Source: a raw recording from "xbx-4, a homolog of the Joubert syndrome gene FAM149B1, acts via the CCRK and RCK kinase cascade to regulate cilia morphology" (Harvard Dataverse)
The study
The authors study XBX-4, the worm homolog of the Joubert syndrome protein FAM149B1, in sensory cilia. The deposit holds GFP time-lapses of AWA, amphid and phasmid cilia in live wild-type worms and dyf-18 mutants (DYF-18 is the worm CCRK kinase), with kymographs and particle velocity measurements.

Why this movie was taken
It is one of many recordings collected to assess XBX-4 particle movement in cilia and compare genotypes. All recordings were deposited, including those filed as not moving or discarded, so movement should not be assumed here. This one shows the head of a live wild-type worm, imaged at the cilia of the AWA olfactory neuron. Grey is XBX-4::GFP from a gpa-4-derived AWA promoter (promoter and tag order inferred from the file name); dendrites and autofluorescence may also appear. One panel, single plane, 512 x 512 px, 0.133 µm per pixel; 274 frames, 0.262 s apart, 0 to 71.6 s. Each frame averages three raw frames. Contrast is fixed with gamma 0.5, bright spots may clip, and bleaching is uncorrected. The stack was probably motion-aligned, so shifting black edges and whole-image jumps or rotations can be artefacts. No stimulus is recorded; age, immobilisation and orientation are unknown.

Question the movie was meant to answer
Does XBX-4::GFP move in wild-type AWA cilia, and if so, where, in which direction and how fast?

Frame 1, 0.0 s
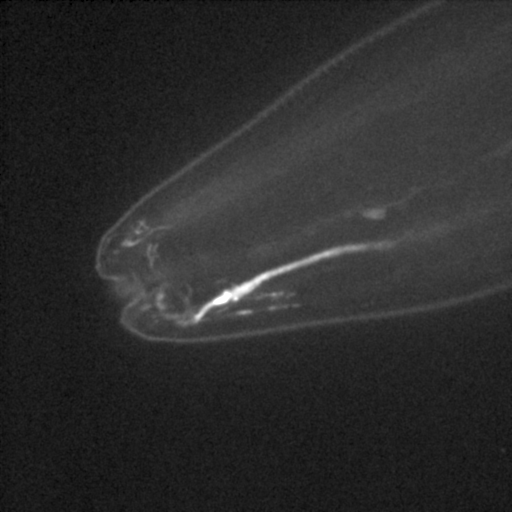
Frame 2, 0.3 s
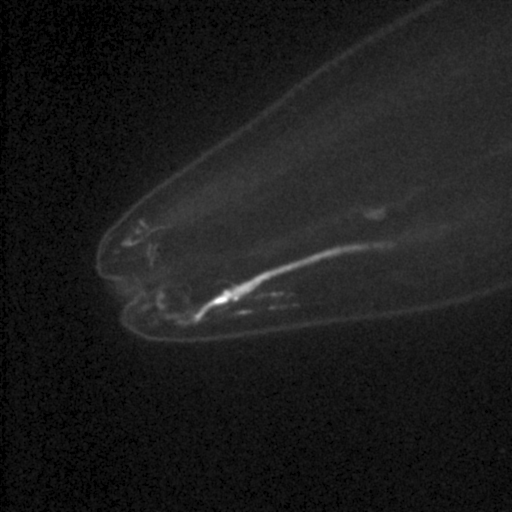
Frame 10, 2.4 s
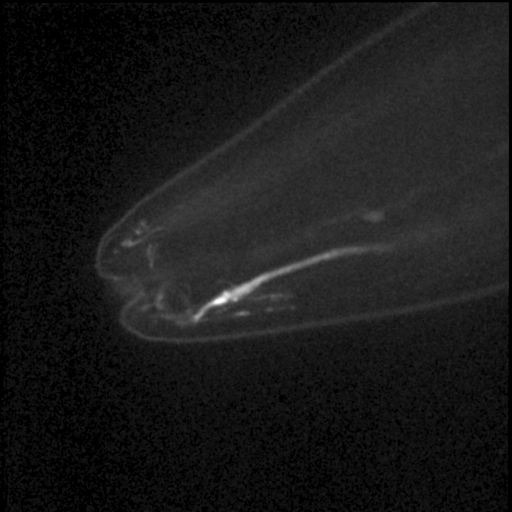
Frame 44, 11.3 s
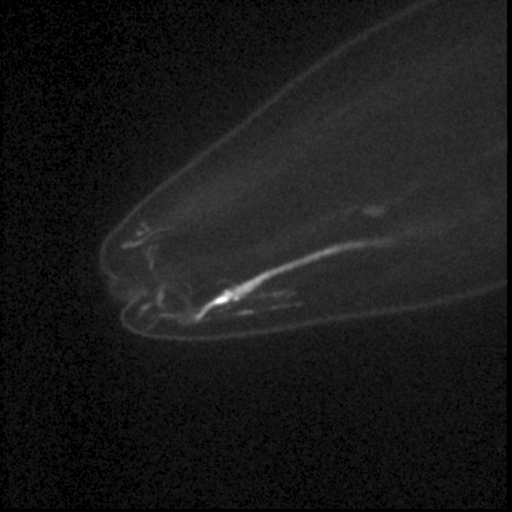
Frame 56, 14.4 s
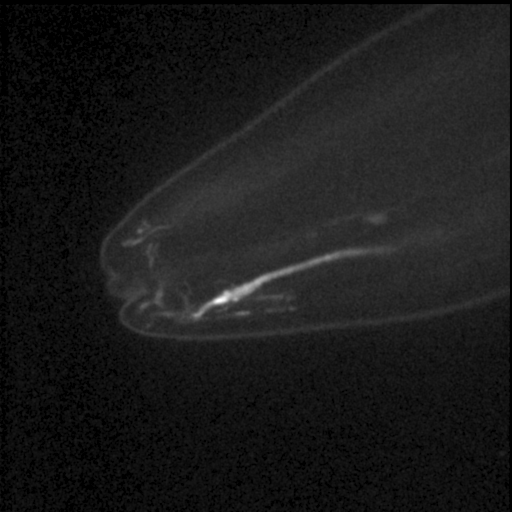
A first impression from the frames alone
Two beaded streaks run backward from the ciliary region with beads that stay in place. Seen: two nearly parallel streaks extend roughly 10 µm behind the base and end at about the same level. Their main beads persist to the end, and the lower streak sometimes extends forward toward the stalk tip. Established: AWA branches spread within amphid sheath glia. Inference: these may be ciliary branches folded backward, carrying immobile XBX-4 clusters, and the shared end could mark a boundary of the glial pocket. Another cell's processes or autofluorescence could also explain them.

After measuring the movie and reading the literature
Fixed beaded lines beside a smell neuron
In one wild-type worm, two thin beaded lines of glow run backward beside the base of a smell neuron's cilium and their main beads stay in place for over a minute; they may be stray side branches of that neuron, a kind already reported in mutants, but what they belong to was not tested.

The tests that would say what these lines are could not be run: no AWA membrane marker, non-transgenic worm, z-stack or bead bleaching is available. Only the structure and its stillness are shown, in one worm.

AWA is an olfactory neuron whose one cilium normally breaks into fine branches that spread forward and sideways into the lips, inside sheath glia (PMC3965213). Here, between the bright AWA base and the nearer body wall, two beaded lines run backward. They are visible in single frames and every sub-average. The lower spans about 9 um, the upper about 5 um before glare hides it. Their far ends agree to about 0.5 um, and they respond oppositely to focus, so they probably lie at different depths.

The main beads stay. Profiles at start and end correlate at 0.95-0.96, though only 0.86-0.87 when focus shifts and extra peaks appear. Net bead shifts along x are below 0.5 um. Distal beads swing with the head; I read that as tissue stretch, though only vertical displacements correlate consistently with the dendrite. Injected spots a tenth as bright as the main bead, moving outward at 0.6 um/s, were detectable and no such signal was present. Slow apparent motion at -0.3 to -0.5 um/s was, with unstable sign between two versions of the test, so slow or inward transport is not excluded.

Processing is an unlikely source. Each frame averages three raw frames, and smoothing and alignment could blur beads or hide fast particles, but would not create two ridges that stretch and focus independently of the dendrite. Single-plane excerpting matters more: gaps between beads and the shared end may be where a process leaves focus.

The best guess is AWA processes (about 60%). Weaker stubs or streaks occur near the base in 2 of 5 other movies, and the lower tail brightens with the AWA base. Against this, the long pair recurs in 0 of 5, contact with the stalk fails its test, and the main bead follows body and wall brightness rather than the base. Fading does not separate GFP from autofluorescence. A glial-pocket boundary has no evidence.

Branches from the AWA base are already known after loss of ciliary transport (PMC11593760) and in tub-1 mutants (PMC6624019). What could be new is only XBX-4 in fixed beads along such branches in a wild-type background, if they are AWA. The source paper could not be opened and its record does not mention this.

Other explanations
1) Autofluorescence or other constant anatomy (about 18%). For: main lower bead fades like wall and body (ln change -0.32 against -0.27 and -0.29) and covaries with them. Against: brighter than cuticle; no such pair in four other usable movies, which differ in plane and orientation. The upper bead's larger fall (-0.69) is confounded by focus.
2) Another cell's processes, or sheath-glia uptake of vesicles (about 18%). For: vesicles from the AWA base can be engulfed by glia (PMC8492061 abstract). Against: narrow ridge continues between the beads of the lower streak, though static inclusions in a thin glial process could look alike.
3) Processing artefact (about 4%): see full report.
4) Stalled transport trains in backward cilia: not separable from fixed clusters here.

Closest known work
Nearest, PMC11593760 (opened): branches from the AWA periciliary membrane in IFT mutants or after 5 h of kinesin inactivation; they contain microtubules and signalling proteins but not KAP-1/OSM-3. Same: processes beside the AWA ciliary base. Differs: IFT loss, membrane marker and receptors, no XBX-4, no bead tracking. Left as possibly new: XBX-4::GFP beads in such processes in one wild-type-background worm, if they are AWA.
PMC6624019 (opened): tub-1 mutants have AWA PCMC branches; differs in genotype and marker.
PMC9391949 (opened): AWA with gpa-4delta6 myr-GFP; caption marks 'dendritic branches'; figure not viewable, genotype unknown. If wild type has them, little is new.
PMC3965213 (opened): EM of wild-type AWA cilium with up to 80 branches going dorsally and ventrally into lips within sheath glia; passages read give no backward 9 um streaks; volume covers 14 um from the nose.
PMC13126320 (opened): xbx-4 behaviour; nothing on this localisation in passages found.
PMC8492061 (abstract only): vesicle uptake by glia, a rival.

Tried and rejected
Fading as a GFP test: uninformative. First velocity test without injected particles: dominated by tissue stretch, replaced. Body-wall and dendrite x-registration: hit or approached the search limit by sliding along edges, not used. Frame 1 brightness: whole image including background is raised, excluded. Base coupling: overlapping windows, demoted. A repeat with separate windows was not run within the call budget. Frequency in wild type: not estimable from four worms in single planes.

